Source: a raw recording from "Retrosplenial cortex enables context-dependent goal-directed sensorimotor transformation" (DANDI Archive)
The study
Thirsty head-fixed mice learn to lick for water within 1 s of a brief whisker deflection, but only during one of two alternating background noises; licking after a tone is always rewarded. The authors ask how context changes the flow of cortical activity from sensation to movement.

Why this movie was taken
One of many sessions, a calcium-insensitive, light-only control for laser silencing. Awake mouse, left dorsal cortex through the cleared skull, widefield dF/F; no single cells. Marker tdTomato (inferred; file says jRGECO1a; ChR2 probably absent): changes reflect blood, movement or stray light, not calcium. Anterior right, lateral up, midline along the bottom; top right corner is outside the brain and can flicker. 27.8 µm pixels, enlarged 2x; 10 frames/s (5 raw frames averaged), 0-19.9 s. Four successive 5 s trials are joined, so the picture jumps every 5 s. Brown noise (whisker rewarded). Blue laser (x from left, y from top): 1-2 s, no stimulus, no lick (94%, 60%); 6-7 s, tone, lick ~6.8 s (72%, 31%); 11-12 s, whisker, lick ~11.8 s (72%, 74%); 16-17 s, whisker, lick ~16.6 s (control site just off left edge). Water follows each lick. Scale -2.5% (black) to +9.1% (white); each pixel's 25th percentile subtracted; no haemodynamic, motion or bleaching correction.

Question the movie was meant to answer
Without a calcium signal, does brightness change around laser, stimuli or licking, and where and when?

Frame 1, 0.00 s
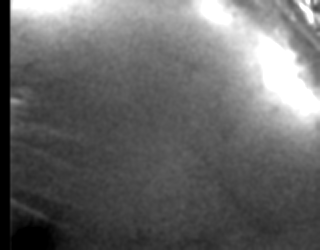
The left dorsal cortex of an awake, thirsty mouse is being viewed through cleared skull, as neurons and the vessels that feed them. Whisker deflection normally excites the barrel cortex through the thalamus, and activity then spreads to whisker motor and frontal areas that help turn it into licking. Active tissue draws in blood, which in other work arrives about a second later and absorbs light. Here the inferred marker, tdTomato, does not sense calcium, so neuronal firing cannot brighten it directly. The coming laser, whisker, tone and lick trials therefore test what blood, movement and stray light contribute alone.

At this moment the mouse is in the rewarded-whisker context, before any laser or stimulus. Most of the cortex sits evenly only slightly above its own low baseline, with no focus over the sensory or motor areas. The anterolateral margin and the posterolateral edge are far above baseline, while the posteromedial corner is below it. Such strong change hugging the borders probably reflects a shift of the brain or skin, or light at the window edge, rather than local blood flow. Fine oblique streaks posteriorly are probably vessels, slightly displaced or altered in calibre. One frame cannot separate these causes.

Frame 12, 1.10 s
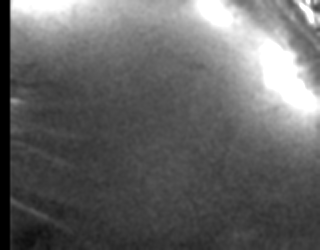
The cortex shows no focal response about 0.1 s after the blue laser came on. Tissue around the anterior laser site stays close to its earlier level, with no spot or spreading front. Since tdTomato cannot report firing, this says nothing about whether neurons there changed activity; it shows only that the light has not yet added an obvious local artefact. A blood response would probably need longer to develop.

Before the laser, the posterior streaks and the dark posteromedial corner waxed and waned without a lasting trend, as expected if pulse, breathing or small brain movements slightly displace vessels. Between 0.9 and 1.1 s the corner recovers toward baseline by about a percentage point, more than in those earlier fluctuations, and medial and central cortex lighten by roughly half a point. The bright anterolateral margin keeps the same extent. A change strongest at one corner fits a small shift of brain or overlying tissue there, though stray laser light or a slow drift cannot be excluded. The timing fits the laser, but one frame cannot establish that it is the cause.

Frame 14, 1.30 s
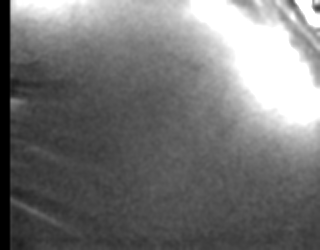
The brain or overlying tissue most likely shifts back and forth here, producing signals unrelated to calcium. By 1.2 s the medial and posterior cortex is about 1.5-3 percentage points brighter, most at the posteromedial corner, while the anterolateral glow has shrunk. Thin dark posterolateral vessels sharpen, and the posteromedial vessel brightens beside a dark flank, a paired pattern expected when a vessel edge moves. By 1.3 s this has largely reversed posteriorly and partly over central cortex, and the anterolateral glow has spread well inward from the margin.

Changes of several percent within 0.1 s, opposite at the two ends of the cortex, are too fast and too patterned for a blood response, and added blood would normally darken tissue. A face or body movement is probable, though the mouse itself is out of view. It may be spontaneous, or prompted by the mouse seeing the laser come on 0.2 s earlier; one trial cannot tell. Steady stray laser light now seems less likely than before, because it should not shrink the glow and then expand it. The glow is centred on the margin, lateral to the laser site, which shows no spot of its own.

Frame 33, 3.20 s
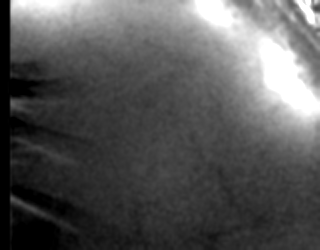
The brain or overlying tissue appears to settle after its shift, without following the laser. The anterolateral glow stays broad until at least 1.6 s, then retracts to the margin by 1.9 s, while the laser is still on, and it barely changes through 3.2 s. The posterior edge instead stays below baseline from 1.4 to 3.2 s. Direct stray light should have lasted until the light went off at 2.0 s. Nothing focal appears or vanishes at the anterior site when the light ends.

The cortex brightens from 1.6 s to a peak near 2.2 s, dims slightly by 3.0 s, then loses a full percentage point by 3.2 s, when the posteromedial corner falls below baseline again and dark bands beside the posterior vessels deepen. Extra blood drawn in after a movement or arousal could add to the slow part, but a drop within 0.2 s is too fast for most of it, so renewed displacement is the likelier cause. Faint dark vessel-like lines across the anteromedial cortex could come from either. Without a view of the mouse or a blood correction, the two cannot be separated.

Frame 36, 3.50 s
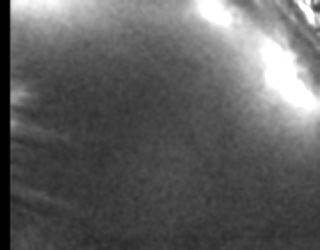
The brain or overlying tissue probably shifts again, this time without any trial event: the laser has been off for more than a second, and there is no stimulus or lick. At the posterior edge, tissue below baseline at 3.2 s is well above it by 3.3 s, peaks at 3.4 s and has largely settled by 3.5 s. The posteromedial vessel reverses its pattern, from a bright line with a dark flank on its lateral side to a bright lateral flank with a dark line medially. That reversal fits a vessel edge moving from one side of its usual position to the other; dilation or blood filling would not readily produce it within 0.2 s.

The anterolateral glow barely changes, so the disturbance is strongest posteriorly, perhaps through tilt or uneven displacement. The anteromedial dark lines also fade by 3.3 s, and central cortex regains over half a percentage point in that one step, so these too were probably displacement rather than blood inflow. A spontaneous body movement is a plausible trigger, but the mouse is unseen.

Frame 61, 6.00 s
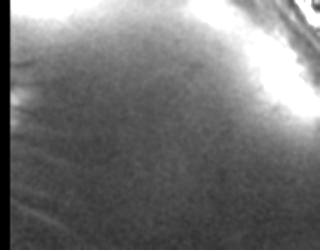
The brain or overlying tissue keeps shifting with no trial event. By 3.9 s the posterior edge has dropped just below baseline and the posteromedial vessel is a bright line again, which supports vessel displacement. The anterolateral glow roughly doubles its area by 4.3 s, with no laser on, then retracts. The cortex, especially laterally, brightens more gradually from 3.6 s to a peak near 4.4 s and then stays bright; a fall in blood volume could contribute, but so could displacement.

The switch to a bright posterior edge and dark vessel line by 5.2 s spans the join between trials, so it is not a continuous response. The glow widens again from about 5.5 s, before the laser and tone begin at 6.0 s, when the vessel line is bright again and the posterior edge still bright, so one back-and-forth displacement cannot explain every pattern. Because most of the widening precedes the laser, light is not needed for it. The laser site, now near the glow's inner edge, shows no distinct spot, and a blood response to the tone would be premature.

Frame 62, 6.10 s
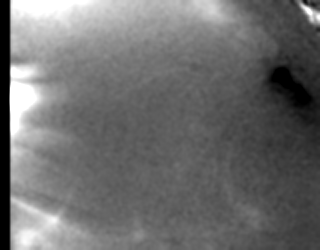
The brain or overlying tissue probably lurches about 0.1 s after the tone and laser begin. The anterolateral margin drops from far above baseline to below it in one frame, further than its earlier retractions, while the posterior edge brightens strongly. The posteromedial vessel becomes a sharper bright line with a dark lateral flank, and tissue medial to it brightens, as uneven displacement or tilt would produce.

Blood is too slow to explain this, and stray laser light could not push tissue below baseline. The glow's collapse with the laser still on also weakens the laser contribution I left open at 6.0 s. The laser site, medial and posterior to the dark patch, shows no focal spot.

In other work, sounds trigger face and body movements this quickly, well before the lick at about 6.8 s, so a tone-evoked movement is plausible. But similar shifts occurred without any event, the mouse is unseen, and tone and laser coincide, so one trial cannot assign the cause.

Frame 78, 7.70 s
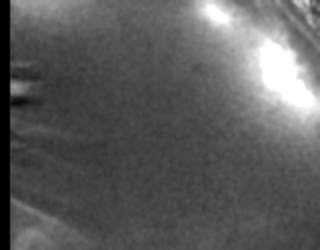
The brain or overlying tissue most likely stays displaced while the mouse prepares and makes its lick, then swings the other way. After a brief partial rebound at 6.2 s, the anterolateral fall deepens and spreads across lateral and anterior cortex by 6.6 s, just before the lick at about 6.8 s, while the posterior edge and posteromedial corner stay bright. It lifts by 6.9 s, a small glow shows at 7.0 s, and the fall returns at 7.2 s before giving way to a bright margin by 7.4 s that grows by 7.7 s. Cortex along the midline stays 2-5 percentage points brighter from 6.1 to 7.3 s, whichever way the margin swings. The corner drops below baseline at 7.4 s and rebounds, and the posterior edge surges at 7.5 s before settling.

The fall's return after the laser ended at 7.0 s argues against light as its cause. Jaw and tongue movements are a plausible driver: in other work chewing and licking are among the strongest causes of brain movement within the skull (PMC12119086). Mice typically lick at 6-8 Hz, too fast for these frames to follow faithfully.

Central cortex is also dimmer at 7.7 s than at 6.1 s, but it had already dimmed by 6.5 s and brightened again at 7.0 s. That speed points to displacement; blood drawn in by tone or movement could add only later.

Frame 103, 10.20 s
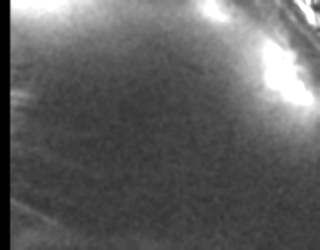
The brain or overlying tissue makes its largest posterior swing so far, well after the tone and with the laser off since 7.0 s. From 7.8 s vessels at the posterior edge form paired bright and dark bands, and the posteromedial vessel is a dark line with a bright lateral flank again. The anterolateral glow almost vanishes at 7.9 s and returns within 0.1 s. At 9.0 s the posterolateral edge falls to or below the bottom of the scale; by 9.1 s much of it is at or above the top, a swing of more than 11 percentage points in 0.1 s, and at 9.2-9.3 s the brightness covers the whole posterior edge. By 9.8 s, after another one-frame lapse of the glow, the 8.5 s vessel pattern has largely returned, as expected if tissue moves away and springs back.

Blood volume could hardly change this fast or reverse so completely. Drinking, swallowing or a body movement after the reward is plausible, but unseen. Central cortex does not darken progressively through 9.8 s, yet stays nearly 1 percentage point dimmer than before the tone even when the anterolateral margin is as bright as it was then. Extra blood could hold it down, although a changed resting position could too.

At 10.2 s a new trial has begun, so its calmer vessels and brighter posterolateral margin are a fresh starting state, before whisker or laser.

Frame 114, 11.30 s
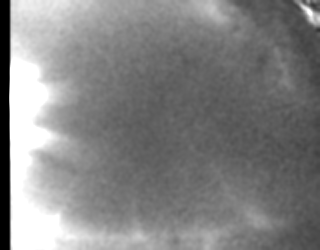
The brain or overlying tissue probably lurches after the whisker deflection, about half a second before the lick. The posterolateral edge was already slipping below baseline by 10.8 s, before the stimulus. At 11.1 s it darkens sharply beside a bright vessel flank as the anterolateral glow shrinks. By 11.3 s the posterior edge exceeds the top of the scale, a local swing of over 11 percentage points in 0.2 s, while the glow nearly vanishes.

The opposite ends change as they did after the tone, strengthening the case for stimulus-evoked or lick-preparatory movement, though the mouse is unseen. Blood is too slow, and steady laser light should not spare the posterior edge at 11.1 s.

Central cortex also brightens by roughly 1–2 percentage points, and cortex along the midline by about 4, with no barrel-cortex focus, so movement could mimic broad activation in a calcium recording. In other tdTomato mice, whisker deflection likewise evoked no clear response, while midline and frontal regions brightened somewhat (PMC8285666). A faint oblique streak crosses near the laser site, brightest anteromedial to it; the same line appeared after the tone at 6.1 s, with the laser elsewhere, so a displaced vessel is far likelier than local stray light.

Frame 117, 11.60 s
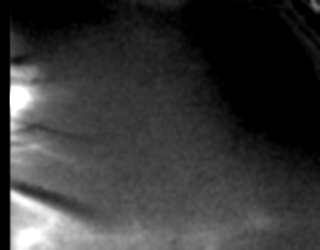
The brain or overlying tissue probably undergoes a second, wider displacement as the mouse prepares to lick at about 11.8 s. At 11.4 s an anterolateral patch falls below baseline while the posterior edge is still very bright. By 11.5 s the patch has shrunk and most of the edge has collapsed, exposing sharp vessels; the posteromedial one is a dark band with a bright medial flank. By 11.6 s much of the anterior and lateral cortex, including the posterolateral corner, is at or below the bottom of the scale.

A similar spread preceded the lick after the tone, so jaw, tongue or postural movement is a likely shared cause, though unseen. Central cortex loses the brightening seen at 11.3 s, about 2 percentage points in 0.3 s. Early blood inflow might add slightly, but no barrel-cortex focus appears. Cortex along the midline keeps much of its brightening.

The part of the streak nearest the laser site fades with the laser still on, as a shifting vessel would and steady light would not.

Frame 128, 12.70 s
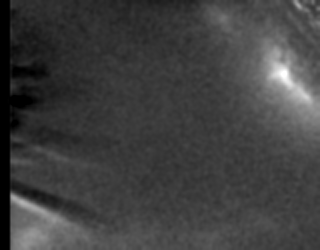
The brain or overlying tissue most likely swings repeatedly while the mouse licks and then probably drinks, repeating the tone-trial sequence. The anterolateral fall deepens through the lick at about 11.8 s, nearly lifts by 12.0 s and returns by 12.2 s. It lasts to 12.6 s, then gives way to a glow at the margin by 12.7 s. The posterior edge runs roughly opposite, dimming from 11.9 s to below baseline at 12.1 s, rebrightening by 12.5 s and ending below baseline.

Because the fall returns after the laser ends at 12.0 s, light does not explain it, and the laser site shows no spot. The same order after two different stimuli favours licking or drinking movements as the shared driver, although the mouse is unseen.

Cortex along the midline stays about 2-4 percentage points above its level before the whisker until 12.4 s, then drops abruptly at 12.5 s, while the anterolateral fall is still present. Medial and central cortex dims with it and partly lightens as the margin reverses at 12.7 s. Changes within 0.1-0.2 s that partly follow the margin fit displacement better than blood inflow, although a slower blood contribution cannot be excluded. No barrel-cortex focus appears.

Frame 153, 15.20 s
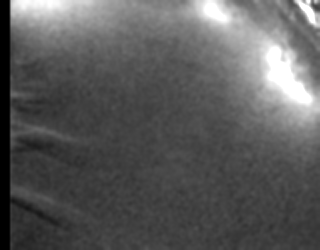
The brain or overlying tissue probably makes one more full swing after the reward, then holds a nearly steady position. The anterolateral glow grows by 13.0 s as posterior vessels form paired bright and dark bands. It collapses below baseline at 13.2 s, and by 13.4 s the fall covers much of the lateral and anterior margin. At 13.5 s the glow re-emerges as a small spot while part of the posterior edge stays bright. By 14.0 s the margin exceeds the top of the scale, and it stays there through 14.8 s, with the laser off since 12.0 s, so light is not needed. Drinking that ends and gives way to a new posture is plausible, but unseen.

Central and medial cortex is still above baseline at 13.2 s, then dims by about 1 percentage point by 13.5 s. It stays dim through 14.8 s while the glow grows from a spot to its full extent, leaving it about 0.9 point below its pre-whisker level with the margin just as bright. This persistence makes blood inflow after the movement or lick more likely than before, although the quick onset means displacement contributes. The darkest patch is medial, with no barrel-cortex focus.

By 15.2 s a new trial has begun, so its brighter cortex and posterolateral margin are a starting state, before whisker or laser, not a recovery.

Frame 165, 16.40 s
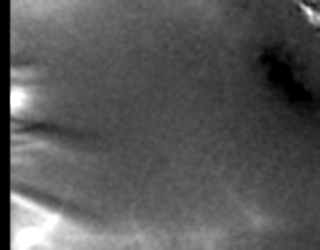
The brain or overlying tissue probably lurches after whisker deflection, before the lick at about 16.6 s, much as on the earlier stimulus trials. Before the stimulus, the anterolateral glow holds while the posteromedial corner darkens at 15.6 s, recovers at 15.8 s and is dark again at 16.0 s. By 16.2 s the glow has collapsed; it partly returns at 16.3 s, and by 16.4 s its core is below the bottom of the scale, a swing of over 11 percentage points within 0.4 s. The posterior edge peaks at 16.3 s and the corner climbs nearly to the top, while the posteromedial vessel becomes a dark band with a bright medial flank, as a displaced vessel edge would.

The laser now targets a control site beyond the imaged cortex, so the anterolateral fall does not need light there. Stray light might add to the posterior brightening, but would not reverse the vessel. A faint anteromedial patch, where the 11.3 s streak was brightest, also favours displacement over light. No barrel-cortex focus appears, and a full blood response would be premature.

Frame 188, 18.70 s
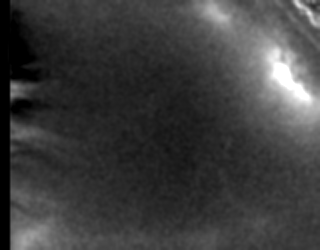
The brain or overlying tissue most likely keeps swinging through the lick at about 16.6 s and probable drinking. The anterolateral fall nearly lifts by 16.8 s, returns by 17.0 s and gives way to a glow by 17.4-17.6 s, repeating the order of the two earlier lick trials. It then falls again at 17.8 s, covering most of the anterior and lateral cortex from 18.1 to 18.5 s, before the glow returns by 18.7 s. These later swings follow laser offset at 17.0 s, so light is not needed; the posterior edge, nearest the laser, even falls below baseline at 16.8 s with the laser still on. The posteromedial vessel's dark band and bright medial flank disappear at 17.6 s and return by 18.3 s, as displacement would produce.

The posterior edge is bright at both 17.6 and 17.9 s, while the anterolateral margin is in opposite states, so a single tilting motion is too simple.

Central cortex drops nearly 2 percentage points between 17.8 and 18.1 s, too fast for blood alone, then stays dim through 18.7 s despite the margin reversing. As after the previous whisker trial, delayed blood inflow may help to hold it down, but the onset and the partial brightening at 17.9 s implicate movement too. No barrel-cortex focus appears.

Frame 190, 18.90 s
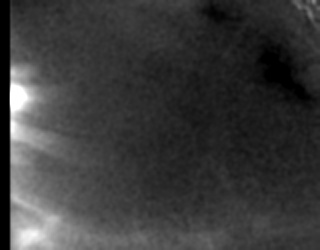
The brain or overlying tissue probably lurches again, more than two seconds after the lick and almost two after the laser ended, so neither an immediate lick response nor stray light is needed. The anterolateral glow collapses to near neutral by 18.8 s, and its core is below the bottom of the scale by 18.9 s. Over the first step the dark posterolateral edge spreads inward; then part of it jumps from the bottom of the scale to the top, over 11 percentage points in 0.1 s, far too fast for blood.

The two ends therefore fall together before moving oppositely, further evidence against simple tilt. The posteromedial vessel's dark lateral flank sharpens at 18.8 s and is largely gone by 18.9 s, as displacement would produce. Continued drinking or a posture change is plausible, but unseen.

Central cortex stays dim throughout, with slight posterior and lateral lightening. That persistence keeps a slower blood contribution possible, though no barrel-cortex focus appears.

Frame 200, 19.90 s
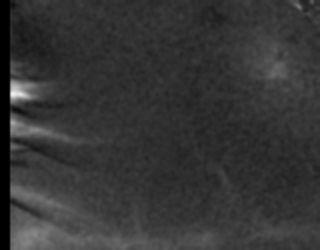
The brain or overlying tissue probably makes two more broad swings, over two seconds after the lick and with the laser off since 17.0 s. By 19.1 s the fall covers the anterior and lateral cortex, including the posterolateral corner, while the posterior edge exceeds the top of the scale. It begins to retreat by 19.4 s and gives way to a weak anterolateral glow by 19.6 s, then returns at 19.8 s and lifts again at 19.9 s, so the tissue has not settled when the trial ends. Central cortex darkens and lightens with the first of these swings by about half a percentage point, which favours movement over blood for that part. The posteromedial vessel keeps a bright lateral flank and dark medial line from 19.1 s, even as the anterolateral margin reverses, so displacement is uneven. Continued drinking or a posture change is plausible, but unseen.

Across the four trials, the laser-only trial showed milder shifts, while stimulus and lick trials showed large swings outlasting the light, with no laser-site or barrel-cortex focus. Movement is therefore the likeliest main source, with a slower blood contribution unresolved.

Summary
In this task, whisker deflection normally excites barrel cortex, and activity then spreads to frontal areas that help drive licking, with blood following about a second later. The inferred tdTomato marker cannot report that firing, so the movie shows what movement, blood and light contribute without it. In the laser-only trial, the cortical surface shifted modestly, including at 1.2-1.3 s and at 3.3-3.5 s, long after laser offset. After the tone, the anterolateral margin collapsed by 6.1 s, before the lick at about 6.8 s. Whisker trials did the same by 11.1-11.3 s and 16.2-16.4 s. Around and after each lick, the margin swung back and forth, posterior vessels formed paired bright and dark bands, and midline cortex brightened by several percentage points; swings continued to 9.8, 13.9 and 19.9 s. Brain or overlying tissue moving during licking and probable drinking is the likeliest main cause; in other work licking is among the strongest drivers of brain movement (PMC12119086). Central cortex also ended about 1-2 points dimmer in all three lick trials, possibly through blood inflow.

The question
Largely answered for where and when, only partly for why. Brightness changes strongly without a calcium signal, mainly at the anterolateral margin, posterior edge and midline, beginning about 0.1-0.3 s after tone or whisker and outlasting the lick (6.1-9.8, 11.1-13.9, 16.1-19.9 s). Central cortex changes less, by roughly 1-2 percentage points. The laser adds no obvious spot at the imaged sites (1.1, 6.1, 11.6 s), and nothing clearly follows its offset, although weak stray light cannot be excluded. No barrel-cortex focus appears, as reported in other tdTomato mice (PMC8285666). Every stimulus here came with laser and was followed by a lick. In other control sessions of this mouse and two others, the margin also collapsed for one to three seconds or more on all four lick trials, while laser-only trials without licks showed at most brief falls, which favours licking or its preparation over laser. Sensory and movement effects remain unseparated, and blood is unresolved.

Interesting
1. Three lick trials share an order: the anterolateral fall starts before the lick, lifts or nearly lifts at 6.9-7.0, 12.0 and 16.8 s, returns at 7.2, 12.2 and 17.0 s, then gives way to a glow at 7.4, 12.7 and 17.4 s. This may reflect a stereotyped orofacial or postural programme. Moderately sure; test with jaw and body video, muscle recordings and stimulus trials without licks.

2. The lateral margin is bright at every trial start (0.0, 5.2, 10.2, 15.2 s) and again before the tone and first whisker trials end (9.9, 14.8 s), but it is still swinging at 19.9 s. A resting posture, left during licking and regained afterwards, could explain this. The percentile baseline, set low by the falls, would then make rest look bright. Moderately sure about posture; test with continuous recording and frame registration. Vessels and margins move independently, so the tissue may also deform.

3. Lick trials combine early midline brightening (about 3-5 points at its peak) with central dimming 2-3 s after the stimulus, and the four lick trials in other control sessions do the same more smoothly. Midline veins that briefly empty before cortical blood volume rises, as at locomotion onset (PMC11931294), could contribute, although the first 0.1 s is too fast for blood. I am unsure; test with haemoglobin-absorption imaging and pupil recording.

